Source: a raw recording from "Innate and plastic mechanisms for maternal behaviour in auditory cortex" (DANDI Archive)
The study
Virgin female mice can learn to retrieve isolated pups while co-housed with a mother and litter. The authors imaged calcium in excitatory or inhibitory neurons of the auditory cortex while playing tones, pup distress calls, or calls morphed in tempo, to ask how much of the cortex's sensitivity to calls is innate and how experience and oxytocin shape it.

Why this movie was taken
It is one of many recordings, repeated across animals, stages and sound sets. This one is the baseline of a pup-naive virgin, before co-housing. It is in vivo two-photon imaging of a calcium indicator (type not recorded) in inhibitory neurons; a cell brightens as calcium rises with firing. The session name lists calls j1a and j3a (non-prototypical) and j8a (prototypical, with the most common syllable interval); sound times are not stored, so changes cannot be matched to a call. One grey panel, about 0.26 s per frame, 58.62 s, cut from the middle of a longer recording (raw frames 527-760 of 1220). A 5-frame (1.3 s) running mean and slight spatial smoothing blur fast events; fine flickering grain is photon noise. Motion and bleaching are not corrected. Contrast is fixed; scale is not recorded.

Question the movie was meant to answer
Do inhibitory neurons in a pup-naive female change activity while prototypical and non-prototypical calls are played, and which ones?

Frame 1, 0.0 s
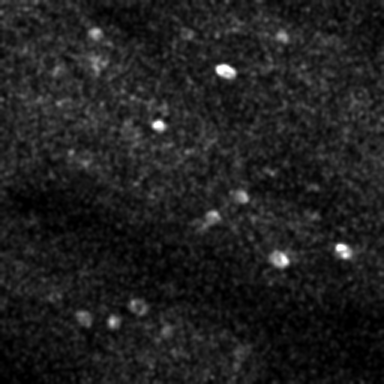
This is a sparse population of inhibitory neurons in the auditory cortex of a living virgin female with no pup experience. In other work, cortical GABAergic interneurons are driven by thalamic and local excitatory input and in turn set the gain, timing and selectivity of neighbouring excitatory cells; some subtypes instead inhibit other interneurons. When such a cell fires, voltage-gated channels admit calcium, which the indicator binds within a fraction of a second and releases more slowly, so each soma reports a smoothed trace of its spiking. The recording asks whether pup calls of prototypical or unusual tempo already engage this inhibition before co-housing.

About a dozen somata stand out, scattered as expected for a minority class, against a faint mesh that is probably labelled dendrites and axons. One lower cell is a ring with a dim centre, as when the indicator stays in the cytoplasm and out of the nucleus. Four or five cells are much brighter than the rest, including the oval soma in the upper field and the small compact one in the close-up. They may be firing, but high expression, better focus or poor health would look the same; only changes over time can separate these. The darker zones are probably shadows of overlying vessels.

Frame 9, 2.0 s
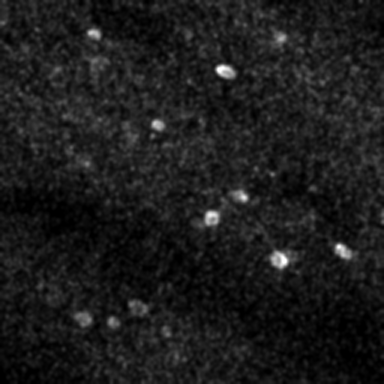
The compact inhibitory neuron and the mesh around it lose calcium signal together, mostly in the first second, and then level off. The neuron falls by about a third and the mesh by about 15%. That is the course expected when firing slows across a local network and calcium is pumped out and buffered while the indicator releases it, so the clip probably opens on the tail of an episode of activity. The oval and far-right somata also lose about a quarter of their signal. The central soma does the reverse and brightens by about 70%, mostly from 1 s, and the cell below and to its right gains a little, with a thin process, probably a dendrite, extending toward the central pair. The changes are therefore cell-specific rather than a shared surge.

Focus drift is a serious alternative for the rises: the central cell now shows a ring with a dim centre, while the lower ring cell has lost its clear outline, as if the plane cut the somata at a new depth. Drift could also contribute to the declines, although a fading mesh around a fading soma fits waning local activity well.

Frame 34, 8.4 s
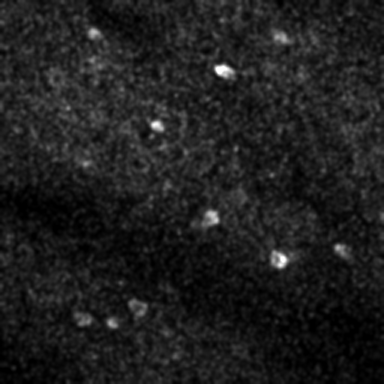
The compact inhibitory neuron has probably begun a new burst, and the tissue around it joins in. Its calcium signal sank, with a partial rebound near 4.3 s, almost into the background by 7.7 s, then roughly tripled within a second to pass its level at 2.0 s. The mesh of labelled dendrites and axons beside it, flat until about 7.9 s, brightens by about a fifth over the same half second, and the oval soma gains too. A fast rise after a slower fall fits calcium entering with spikes and then being cleared, and shared excitatory input could recruit soma and mesh together. The far-right cell dims by about a third as they rise, so this is not a uniform brightness change. The somata do not slide sideways at the onset; a depth shift cannot be excluded.

Between 2.0 and 3.1 s almost every soma dips: the central cell, its upper neighbour, the compact and far-right neurons and the lower-left group. Such a general dip fits a small depth shift better than an excitatory input lost to one pair. The central soma later regains about half of what it lost, while the neighbour stays nearly invisible. Whether a call drove any of this cannot be told.

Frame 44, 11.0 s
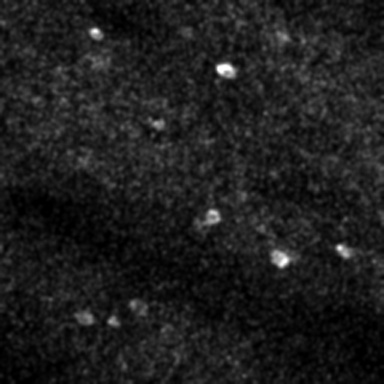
The compact inhibitory neuron and the surrounding mesh pass through one shared calcium episode. Both peak at about 9.2 s, when the mesh is roughly a third above its earlier level, and both are most of the way down by about 10.2 s. The oval and upper-right somata rise within the same second. A volley of excitatory input to this part of the cortex, followed by calcium clearance, would produce this pattern. The fall is nearly as fast as the averaging can show, so it was probably a brief run of spikes.

The far-right cell does the opposite, dropping to about half by 9.2 s and recovering by 11.0 s. Inhibition during the episode is possible, but so is a change of depth. The somata slide slightly together from about 9.5 s, after the peak, and by 11.0 s the central and oval somata show dim centres, probably nuclei. Tissue movement, perhaps from the awake or breathing animal, therefore probably shapes the decline. It explains the rise less well, because mesh and several somata brightened while the field was steady sideways. Without sound times, the episode cannot be tied to a call.

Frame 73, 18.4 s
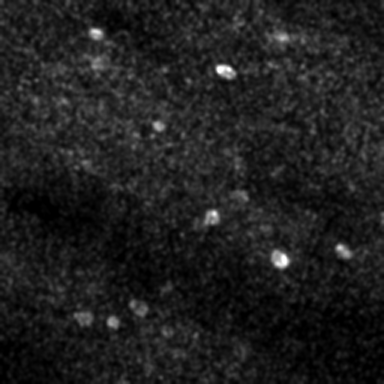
The inhibitory network is mostly quiet until a new shared rise begins at about 17.7 s. The compact neuron lies low, fading further until about 14 s, with a small spot beside it that may be one of its processes, and the mesh around it stays flat. Between 17.4 and 18.4 s the neuron gains about half and returns as a rounder soma, the mesh brightens by about a sixth, and the oval soma and the faint patch at upper left brighten too. The same combination appeared at 8.4 s, so excitatory input may again be recruiting this part of the tissue; a common depth shift is the alternative.

Earlier, the central soma, its upper neighbour and the far-right cell rise and fall together, peaking near 16 s and returning by about 17.4 s. The neighbour had been almost lost at 11.0 s and stays faintly visible afterwards. Shared input could link the three, but so could a plane that briefly settles through all of them. The far-right cell varies by more than half, so it is not simply a steady bright cell, whereas the bright lower-right cell changes little. No call response can be assigned.

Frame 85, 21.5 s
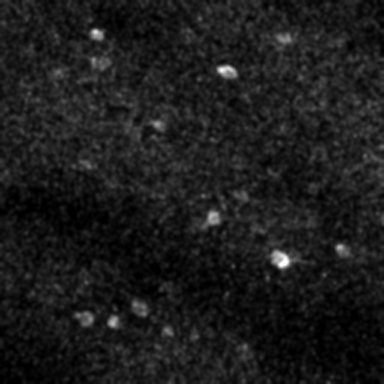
A second shared calcium episode runs through the compact inhibitory neuron and its surroundings, about 10 s after the first. The compact soma and the mesh peak together at about 19.2-19.7 s, the mesh again about a third above its quiet level, and both are nearly back by 21.5 s. The soma near the upper-left corner and the diffuse patch below it brighten and fade with them. A volley of input to this region, then calcium clearance, explains this more simply than a plane that happens to improve every cell there at once.

The far-right cell loses three quarters of its signal, reaching its minimum at about 20.5-21.0 s and then partly returning. It bottoms out a second after the compact cell peaks, when that cell is already fading, so the two are not mirror images; inhibition or loss of focus could each explain it. Movement in depth does occur during the decline: the upper-left patch resolves into a soma with a dim, probably nuclear, centre, and the bright lower-right cell shows a process, probably a dendrite. Calcium entry alone would not reveal new cell parts this way. The episode cannot be tied to a call.

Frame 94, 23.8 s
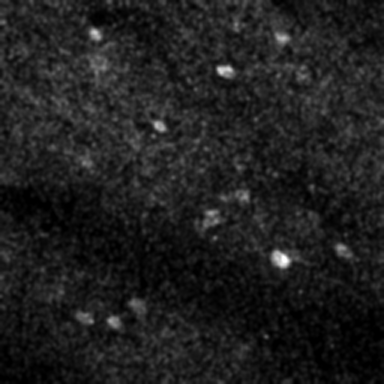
A third shared rise is just starting in the inhibitory network. The tissue was quiet until about 23.0 s; then the mesh at upper left brightens by about a quarter by 23.8 s, and the compact neuron gains more than half and returns as a small, sharp soma. The upper-right cell brightens as well, and a faint ring-like cell emerges beside it. Labelled dendrites, axons and somata rising together fit a common excitatory input to this part of the cortex.

The far-right neuron follows another course, brightening until about 22.5 s and dimming before the others rise. Movement in depth is also under way: the upper-left soma loses its dim-centred outline, the central soma becomes irregular as its upper neighbour sharpens, and a small soma in the lower field disappears. Falling calcium could hide a cell but would not remodel so many outlines together, so the size of each cell's change remains uncertain. The oval soma dims slightly and the lower-right soma stays bright. No call response is secure.

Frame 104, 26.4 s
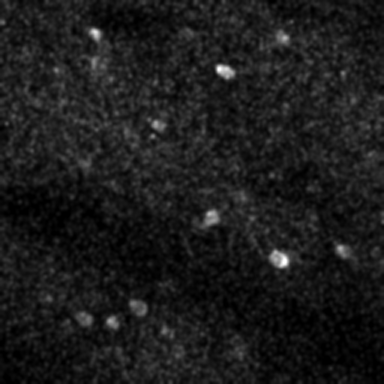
The inhibitory network goes through a third shared episode, about 5 s after the last. The compact neuron gains about half again and peaks near 24.6 s with the mesh, and both fall away by 26.4 s. The oval soma brightens by about 60% to a peak near 25.1 s, and the far-right and lower-right cells also rise and fade. So many cells brightening together, with the mesh between them, makes shared excitation likely, with calcium clearance following. The far-right cell joins this time, so it is not simply opposed to the compact one.

The plane also shifts during the episode. Thin processes, probably dendrites, radiate from the compact soma at about 24.3-24.6 s, and by 25.1 s small spots lie just below it instead, as expected if the plane now cuts dendrites crosswise. Calcium loading could make dendrites easier to see, but would not turn lines into spots. The central soma gathers into a rounder outline as its upper neighbour fades, the small lower-field soma returns, and the faint ring-like cell near the upper-right one is lost. The episode cannot be tied to a call.

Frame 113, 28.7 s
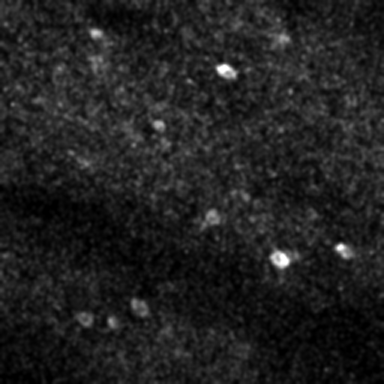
Another shared rise begins in the inhibitory network at about 28 s. The far-right neuron makes the largest gain: it dims until about 27.1-27.6 s, then more than doubles by 28.7 s. The bright lower-right cell gains about a third, the oval cell brightens by about a quarter, the compact neuron sinks and then returns as a small round soma, and the mesh between them brightens by about a fifth. The rise therefore reaches much of the field, though the small lower-left soma does not join. New spikes driven by common excitatory input could load calcium at this speed; the compact and far-right cells again change together.

Movement in depth still affects individual outlines. The central soma opens into a ring around a dim, probably nuclear, centre by 27.6 s while losing signal, and its upper neighbour appears as a faint arc and then as spots. These changes come mostly before the shared rise. No call response is secure.

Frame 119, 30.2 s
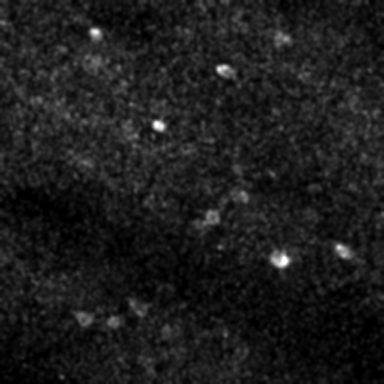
The compact inhibitory neuron reaches the peak of a fourth shared episode, which makes real firing the likeliest reading. Its soma more than doubles between 28.7 and 29.7 s, then eases by 30.2 s, as calcium loaded by a run of spikes would. The mesh around it peaks at the same time, about a third above its quiet level, and is already falling by 30.2 s. This peak comes about 5 s after the one near 24.6 s, which itself came about 5 s after the one near 19.4 s. A repeated input, such as regularly presented sounds, could set that spacing, but so could an internal rhythm.

Other cells peak earlier or not at all. The far-right and oval somata hold until about 29.2 s; the oval soma then loses nearly half its signal by 30.2 s, and the lower-left cells gain nothing lasting. Some of this is probably a new section level: from about 29.7 s the bright lower-right soma changes from a ring to a cup and one lower-left soma loses its ring. That reshaping begins when the compact cell's rise is complete. A particular call cannot be assigned.

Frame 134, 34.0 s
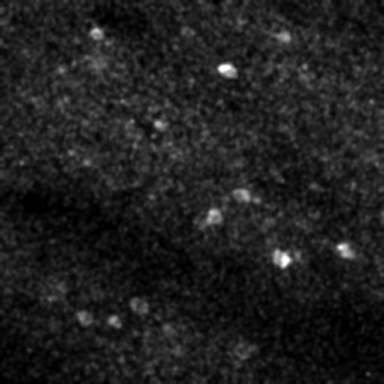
The compact inhibitory neuron loses most of its calcium signal between 30.2 and 31.5 s, as clearance after the run of firing suggested at 30.2 s would predict. It does not simply decay, though: it partly returns as a small, tight soma around 32.3-32.8 s and then fades again. A weak second burst is possible, but the tissue is probably still shifting in depth.

The central soma and its upper neighbour gain signal together, mainly after 31.5 s. Shared excitatory input could do this, but the central soma also fills in its dim centre, and the neighbour changes from a diffuse patch to a compact body with a small spot beside it, probably a process. Elsewhere a lower-left soma regains its ring, a faint ring-like cell emerges in the lower field, and the bright lower-right soma becomes two-lobed. A new section level explains these together better than calcium does. The oval soma also ends brighter, but no call response is secure.

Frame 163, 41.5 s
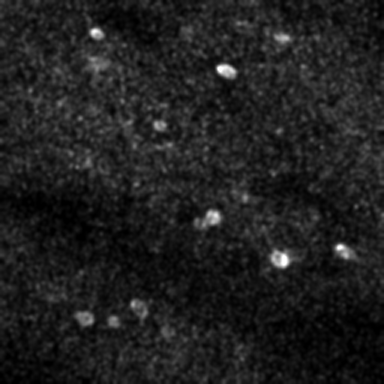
The central soma and its upper neighbour rise together to a peak near 36 s and then lose signal together by 38 s. The neighbour loses more than half and ends as a small spot at 41.5 s; the central cell loses about a third and recovers only after 40.5 s. A shared input that ended could do this, but the somata slide sideways together at about 37-38.5 s, and the upper-right cell nearly disappears at about 37.7 s and then returns. Movement therefore probably cut the pair's signal, and the neighbour was carried out of the plane.

The mesh brightens twice more, weakly, near 34.6 and 39.2 s, which keeps roughly the spacing of about 5 s. The oval soma brightens in both, most strongly near 39 s, while the compact neuron gains only modestly. If the input repeats, its strength or the cells it recruits vary from one time to the next.

The compact soma broadens around a dimmer centre at 35.3 s, with small spots below that are probably dendrites. At 41.5 s the dim centre and fine structures return together, as if the plane has revisited a similar depth. No call response is secure.

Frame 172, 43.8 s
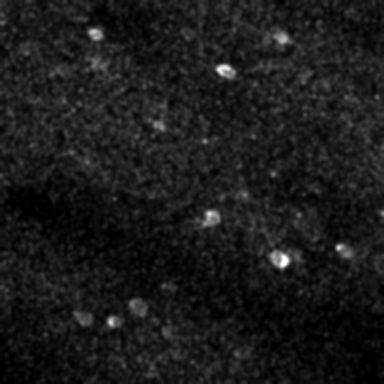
The small lower-left inhibitory neuron shows the clearest gain: its soma brightens between about 42.2 and 43.0 s and stays bright, while the larger soma to its left fades. A short run of spikes could load calcium that quickly in one cell. Movement still competes, because the third soma of that group changes from a ring to a filled, broader disc over the same period, as a new section level would produce.

That shift is clearest around the compact neuron. The dendrite-like spots below it vanish by 42.5 s, its soma dims and becomes irregular by 43.0 s, and a different fine spot, probably another process, appears to its right by 43.5 s. The oval soma opens a dim, probably nuclear, centre from 43.0 s, and the faint soma beside the central one is largely lost. Falling calcium could dim the compact cell but would not exchange these structures. The central soma's upper neighbour returns only briefly as a patch. No call response is secure.

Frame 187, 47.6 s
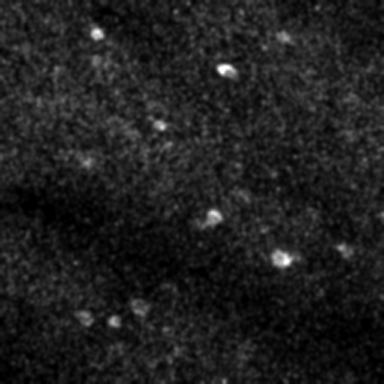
The compact inhibitory neuron brightens twice, but unevenly. It gains by 44.5 s, holds until about 45.6 s, dips by 46.6 s and rises again by 47.6 s. The mesh beside it rises weakly near 45.1 s, roughly on the spacing of about 5 s seen earlier, and again by 47.6 s, so shared input may contribute. Movement contributes too: a thin process, probably a dendrite, appears above the soma at 44.5 s; by 45.6 s it is gone and small spots lie below instead, much as at 25.1 and 41.5 s. Spiking would not exchange one set of processes for another.

The small lower-left neuron loses about a quarter of its signal between 44 and 45.6 s, then recovers almost fully by 47.1 s, so its gain at 43.8 s was not a lasting change. The central soma follows a similar course, weakening around 45.1-45.6 s and rebounding by 47.1 s. This could be common input or a common change of depth. The far-right soma falls by about 40% to a low level by 45.1 s and stays low. The oval soma's dim centre fills in from about 45.6 s, again suggesting a new section level. No call response is secure.

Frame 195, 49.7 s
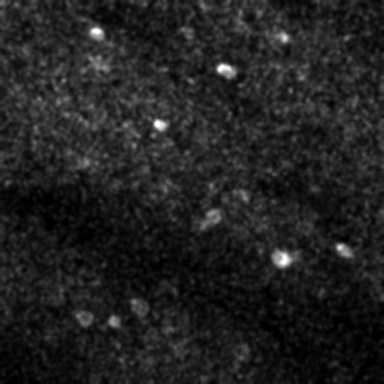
A further strong shared episode begins in the inhibitory network. The compact neuron weakens until about 48.6 s into an irregular, dim body, then nearly doubles by 49.7 s, mostly between 48.9 and 49.4 s, into a small, sharp soma. The mesh around it climbs to about a third above its quiet level, and the upper-right, far-right and upper-left corner somata brighten too. This is the same group as in most earlier episodes, and it falls near a whole number of 5 s steps after them. Common excitatory input is the likeliest cause, and the far-right cell rises with the compact one as it did around 28.7 s.

Movement is present but mostly comes earlier: the somata slide sideways together at about 48 s and return by 49.4 s, and a thin process, probably a dendrite, appears beside the bright lower-right soma at 48.4-48.6 s and then fades. The central soma loses about a third of its signal and opens into a ring around a dim, probably nuclear, centre, which a change in depth explains better than calcium. The oval soma stays nearly constant. The episode cannot be tied to a particular call.

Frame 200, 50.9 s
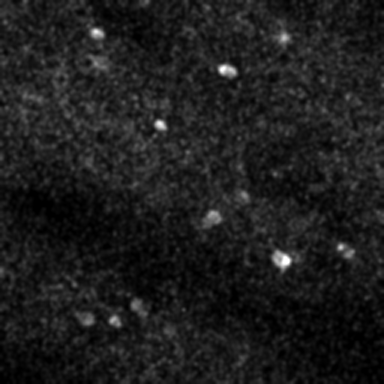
The shared episode ends: the mesh of labelled processes in the upper-left tissue loses signal, mostly after 50.2 s, and the compact neuron follows. The mesh peaks near 50.0 s and is nearly back to its quiet level by 50.9 s; the neuron peaks at about 50.2 s and has lost about a quarter by then. Falling calcium in many dendrites and axons as a common input wanes explains this, with the soma clearing its larger load a little later. The far-right soma dims over the same period, so it again follows the compact cell in this episode.

Some movement in depth accompanies the decline. The far-right soma separates into two unequal lobes by 50.9 s, the central soma's dim centre fills in, two lower-left somata lose their rings as the small one between them sharpens, and a faint lower-field ring cell fades away. These outlines suggest a new section level, which may add to some of the losses but need not explain the gradual fading of the mesh. No call can be assigned.

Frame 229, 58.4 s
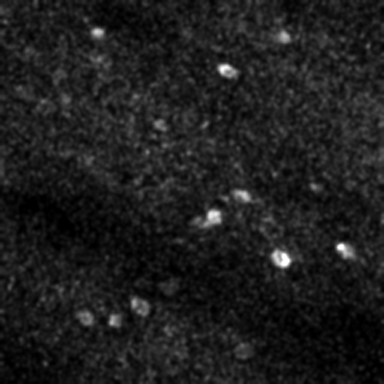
The compact inhibitory neuron loses most of its calcium signal by 53.2 s, as clearance after the shared episode would predict, and the mesh around it returns to its quiet level. By 52.2 s the soma has opened a dim centre with a small spot below it, probably a dendrite, so a depth shift adds to the fall. The neuron recovers modestly near 54.5 s, with a very weak rise in the mesh, nearly fades by 55.8 s and ends weak. An input may have repeated there with little effect.

The central soma and its upper neighbour rise together twice, first peaking near 54.5 s and then again at 58.4 s, with a shared low between; over the interval the neighbour gains from a faint patch to a bright, elongated body. That repeated agreement suggests common excitation, but the final rise also includes the lower-right, far-right and lower-left cells, follows a sideways slide near 57 s, and comes as faint ring-like cells emerge in the lower field. The mesh stays flat then, so this last rise differs from the earlier episodes and a new section level is likely.

The oval soma remains bright, although it is dimmest of all near 57 s only by a modest margin over its earlier lows. No call response can be assigned to a single cell.

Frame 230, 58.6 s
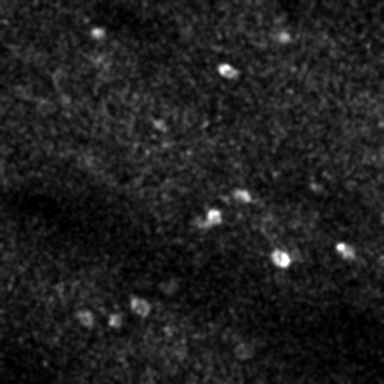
The inhibitory neurons show no clear change over this last quarter-second. The compact neuron stays weak, while the central soma and its upper neighbour hold the gain they had reached by 58.4 s. The oval, lower-right and far-right somata keep their brightness and outlines, and small differences in the mesh around the compact cell are no larger than the grain.

This stability says little about firing: successive frames share most of their averaged data, and an indicator that releases calcium slowly would smooth over a brief pause in spiking. Because the clip ends here, it cannot show whether the joint gain of the central pair would decay like a calcium transient or vanish with another depth shift. Which interneurons, if any, respond to the calls therefore remains open; motion-corrected traces aligned to sound times would be needed.

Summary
Cortical inhibitory neurons shape the gain and timing of neighbouring cells; some receive direct thalamic input and some inhibit one another [PMC4641469]. Here a sparse set in a pup-naive auditory cortex reports firing as calcium in somata and in a mesh of probable dendrites and axons.

The main event is a repeated regional episode. The mesh in the upper-left tissue brightens by about a third for one to two seconds near 9.2, 19.4, 24.6, 29.5 and 50 s, and the compact neuron inside it rises roughly two- to more than fourfold each time. The clip opens on what may be the tail of another. Weaker mesh rises come near 4, 34.6, 39.2, 45.1 and 54.3 s; none is clear near 14 s. The peaks keep a spacing of about 5 s. The upper-left corner soma and the diffuse patch below it tend to join; the oval and upper-right somata do so less consistently. The lower-left cells and central pair do not follow this rhythm. The central soma and its upper neighbour share their own rises near 16, 36, 54.5 and 58.4 s.

Somata also gained or lost dim, probably nuclear, centres, and the field slid sideways near 10, 37.7, 48 and 57 s. The tissue therefore moved, but these slides did not coincide with the onset of the strong episodes.

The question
Inhibitory neurons and their processes in this naive female probably do change activity while calls are played. The compact neuron is the clearest case, with the mesh around it. Movement alone is an unlikely cause: mesh and soma rise together, the mesh keeps much of its pattern, and changes in soma shape do not repeat every 5 s. Sound times are missing, so a response to calls is inferred, not shown. The spacing supports it: counted from the start of recording, the peaks fall on the same regular steps in two morphed-call recordings, one from this mouse and one from another, as an external schedule would produce. It was not clear in this mouse's prototypical-call recording or in a third mouse. Episodes differ in strength, but prototypical and non-prototypical calls cannot be told apart. The small lower-left neuron's brief gains and the central pair's rises are off the rhythm and remain insecure. Steady brightness in the lower-right cell does not show that it ignored the calls.

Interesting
1. Episodes recruit the upper-left mesh strongly and the tissue beyond the dark band hardly at all. Patchy input to labelled interneurons is my preferred explanation (moderate confidence); a local depth shift or sound-triggered movement is less likely but possible. Traces aligned to the sound log, with a calcium-independent structural marker, would test this.

2. The compact neuron responds strongly at some steps and hardly at others. Different calls, adaptation or arousal could cause this (low confidence). Sorting the steps by call would separate the first; pupil and body video would test the last.

3. The far-right neuron fell during the episodes near 9 and 19 s but rose with those near 24.6, 29 and 50 s. Occasional inhibition is possible, but a soma sitting near the edge of the plane fits the mixed signs better (moderate confidence). Elsewhere, shifts of several microns in depth occur in awake mice and change large somata relatively little [PMC7318612], so a small or edge-cut soma would be the most affected. Volumetric imaging would settle this.

